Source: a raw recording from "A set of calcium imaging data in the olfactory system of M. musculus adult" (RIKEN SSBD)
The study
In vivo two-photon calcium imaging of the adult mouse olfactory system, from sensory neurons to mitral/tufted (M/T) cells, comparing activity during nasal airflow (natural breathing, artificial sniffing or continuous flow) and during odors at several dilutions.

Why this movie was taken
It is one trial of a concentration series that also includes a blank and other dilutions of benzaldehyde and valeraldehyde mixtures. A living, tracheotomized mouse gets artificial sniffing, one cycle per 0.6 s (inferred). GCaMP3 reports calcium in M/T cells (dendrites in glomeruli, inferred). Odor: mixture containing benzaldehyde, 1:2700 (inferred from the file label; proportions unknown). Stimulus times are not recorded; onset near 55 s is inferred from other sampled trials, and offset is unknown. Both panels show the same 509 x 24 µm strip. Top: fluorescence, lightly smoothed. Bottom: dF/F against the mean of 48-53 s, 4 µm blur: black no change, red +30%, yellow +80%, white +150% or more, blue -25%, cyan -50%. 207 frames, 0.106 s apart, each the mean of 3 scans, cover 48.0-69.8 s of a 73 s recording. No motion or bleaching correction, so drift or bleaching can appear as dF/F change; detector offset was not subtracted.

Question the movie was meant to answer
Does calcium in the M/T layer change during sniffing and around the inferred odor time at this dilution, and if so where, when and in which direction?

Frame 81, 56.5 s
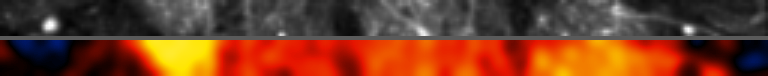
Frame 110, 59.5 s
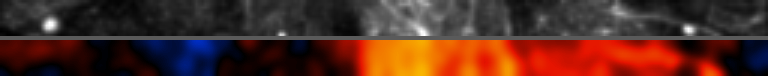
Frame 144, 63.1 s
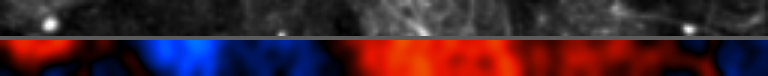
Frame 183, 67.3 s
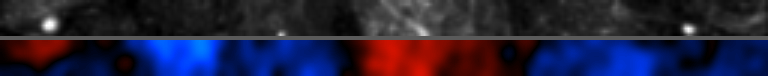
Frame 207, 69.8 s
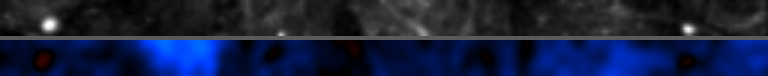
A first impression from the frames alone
The most strongly excited glomerulus falls to a flat floor near 25% below its mean, loses its sniff rhythm and does not recover. The kymograph shows the patch cross its pre-odor mean near 59.5 s, sink until about 62 s, then hold a nearly constant level to the end. Excitation and depression share the same footprint. Its start before the probable odor offset near 62 s and its lack of change afterwards argue against a simple post-odor undershoot. Notes report no such loss in the blank and a loss in all three other odor trials. Inference: a flat level without sniff modulation looks like a floor, so about a quarter of resting fluorescence may report tonic airflow or spontaneous drive that has been removed. Adapted sensory input or presynaptic inhibition would explain both the lower level and the lost modulation.

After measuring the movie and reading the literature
Odor silences a glomerulus's breathing rhythm afterward
In one smell-processing unit of one mouse's brain, an odor first causes strong excitation, after which the calcium signal sinks to a steady dim level and nearly stops following the sniffs until the recording excerpt ends, even though some neighbouring units keep pulsing.

The test that would name the cause, imaging sensory terminals or glutamate in the same glomerulus, cannot be run on these files. What follows separates what is seen from what is inferred.

A glomerulus gathers the input of one kind of sensory neuron. Here the calcium of its output dendrites (mitral and tufted cells) is followed while air is drawn through the nose every 0.6 s, and before odor the patches pulse with each sniff.

Seen. In the 1:2700 trial the third patch is excited to +97%, crosses its resting mean at 59.6 s, loses its pulse from about 61 s, and settles by about 63.6 s at -27%. Its sniff amplitude drops to the control level while the tuft and first patch keep pulsing. The level lies below the troughs of the resting pulse. Excitation and depression share the same edges. One criterion applied to all five movies finds this patch flat and low in 4 of 4 odor trials and 0 of 1 blank; its neighbour P4 also in 4 of 4, R lastingly in 1 of 4, tuft and P1 in none. Bleaching, drift, clipping and frame averaging do not account for it. All trials come from one mouse and one field.

Is it a floor? Only the main trial has a clearly different P3 baseline among odor trials. There a fixed floor predicts 10.9-12.8 and a proportional loss 17.2-19.6; 12.7 is observed. That favours a floor, from a single informative trial.

Inferred. Loss of sensory drive, by adaptation or spike failure, is the best reading at about 45%. The stronger dose is faster in both within-odor pairs, and published work finds that suppressed output calcium goes with suppressed glutamate input. Three measurements go against a simple version. P4 rebounds with sniff-locked bursts when odor ends in Val 1:900, then goes flat again. Strength of excitation does not predict the loss: P4 peaks at +43% to +81% and goes flat, while the tuft reaches +136% and does not. A small rhythm remains in the two 1:100 trials. Inhibition within the bulb (about 32%) fits the rebound, and GCaMP3's weak response at low calcium means flat is not proof of silence.

The observation is confirmed with corrections: the floor comes later than stated, the patch is the most excited in 2 of 4 trials, and lack of recovery is known only to 69.8 s. The nearest opened paper, PMC8059884, already reports adaptation, lost inhalation coupling and sub-baseline suppression. What is left is the sequence within one glomerulus, strong excitation and then a flat level outlasting odor. The likely source paper (Iwata et al. 2017) was not available and may show these traces.

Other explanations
1) Inhibition inside the bulb (presynaptic, periglomerular or interglomerular), about 32%. For: P4's rebound at odor end; P1's initial dip in the main movie. Against: P3 stays flat about 7-8 s after the inferred odor end, when neighbours have mostly subsided; glutamate imaging in print favours loss of input. Not tested here.
2) Intrinsic M/T state after firing (afterhyperpolarization or depolarization block), about 13%. For: flatness follows excitation in the same patch (9 of 9 lasting cases). Against: tuft and P1, 0 of 8, despite peaks up to +136%.
3) Indicator limit: GCaMP3 reports low calcium poorly (established knowledge), so a flat trace may be the foot of its curve. This can accompany any of the above and is not excluded.
4) Simple post-odor undershoot as sole cause: disfavoured for P3, whose mean is crossed before about 62 s in 4 of 4 odor trials. For R in Val 1:100 (63.3 s) it remains possible.
5) Drift, bleaching, focus, blood flow or stopped sniffing: about 4%. Spot stable in the main movie, blank negative, rhythm kept elsewhere. No calcium-insensitive reference channel exists.
Remainder (about 6%): other causes.

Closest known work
NEAREST: PMC8059884 (opened at passages). Same: glomerular glutamate adapts and loses inhalation coupling as concentration rises; M/T calcium suppression is nearly always accompanied by glutamate suppression, often below baseline; OSN adaptation is offered as a cause. Differs: 2-4 s odors; the passages read do not describe excitation followed in the same glomerulus by a flat floor that outlasts odor. That sequence, and the common absolute floor (n=1 informative trial), is what is left.
PMC4585128 (opened at passages): M/T GCaMP2 responses reduced for minutes after 30-s odor, attributed to the periphery. Measures test-pulse responses, not resting level or sniff rhythm.
PMC11908152 (opened at passages): sensitive M/T glomeruli are non-monotonic with concentration, explained by inhibition; supports rival 1. Awake mice.
PMC7335155 (opened at passages): OSN antagonism with mixtures; no persistent floor in passages read.
PMC7378796 (opened at passages): resting OSN and M/T calcium is sniff-locked.
PMC4672005 and PMC3610170, opened at passages: MTC adaptation over sniffs; M/T glomerular calcium with sniffing.
Lecoq et al. 2009 and Inagaki et al. 2020: seen only as citations in a check.

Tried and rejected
Drift, saturation, repeated frames and black-level clipping: rejected as the cause. Stopped sniffing: rejected, P1 and tuft keep rhythm. Absolute percentage: the gray panel gives -55% and the dF/F panel -27% because their offsets differ, so none is claimed. 'Same floor in four trials', as first written, was narrowed: three trials share the same baseline, so only one is informative. Graded speed over all doses was narrowed: 1:900 and 1:2700 both take 4.0 s. Coupling of floor to gap light: r 0.87-0.98 in three trials but only 0.60 in main. Rhythm loss beyond proportion to level: too near noise to decide.
PROCESSING: frames are means of 3 scans at 0.106 s, about 5.7 per sniff, lightly smoothed, from 48-69.8 s of 73 s. Averaging would weaken rhythm in all patches alike, yet tuft and P1 keep it in the same frames; blur cannot create the loss over a patch tens of micrometres wide. The excerpt does hide recovery after 69.8 s. Patches were chosen by eye.
Odor window 55-62 s is inferred; blank responses from 55.6 to about 62 s support it. Odor-afterimage paper not found; last search refused, limit reached.

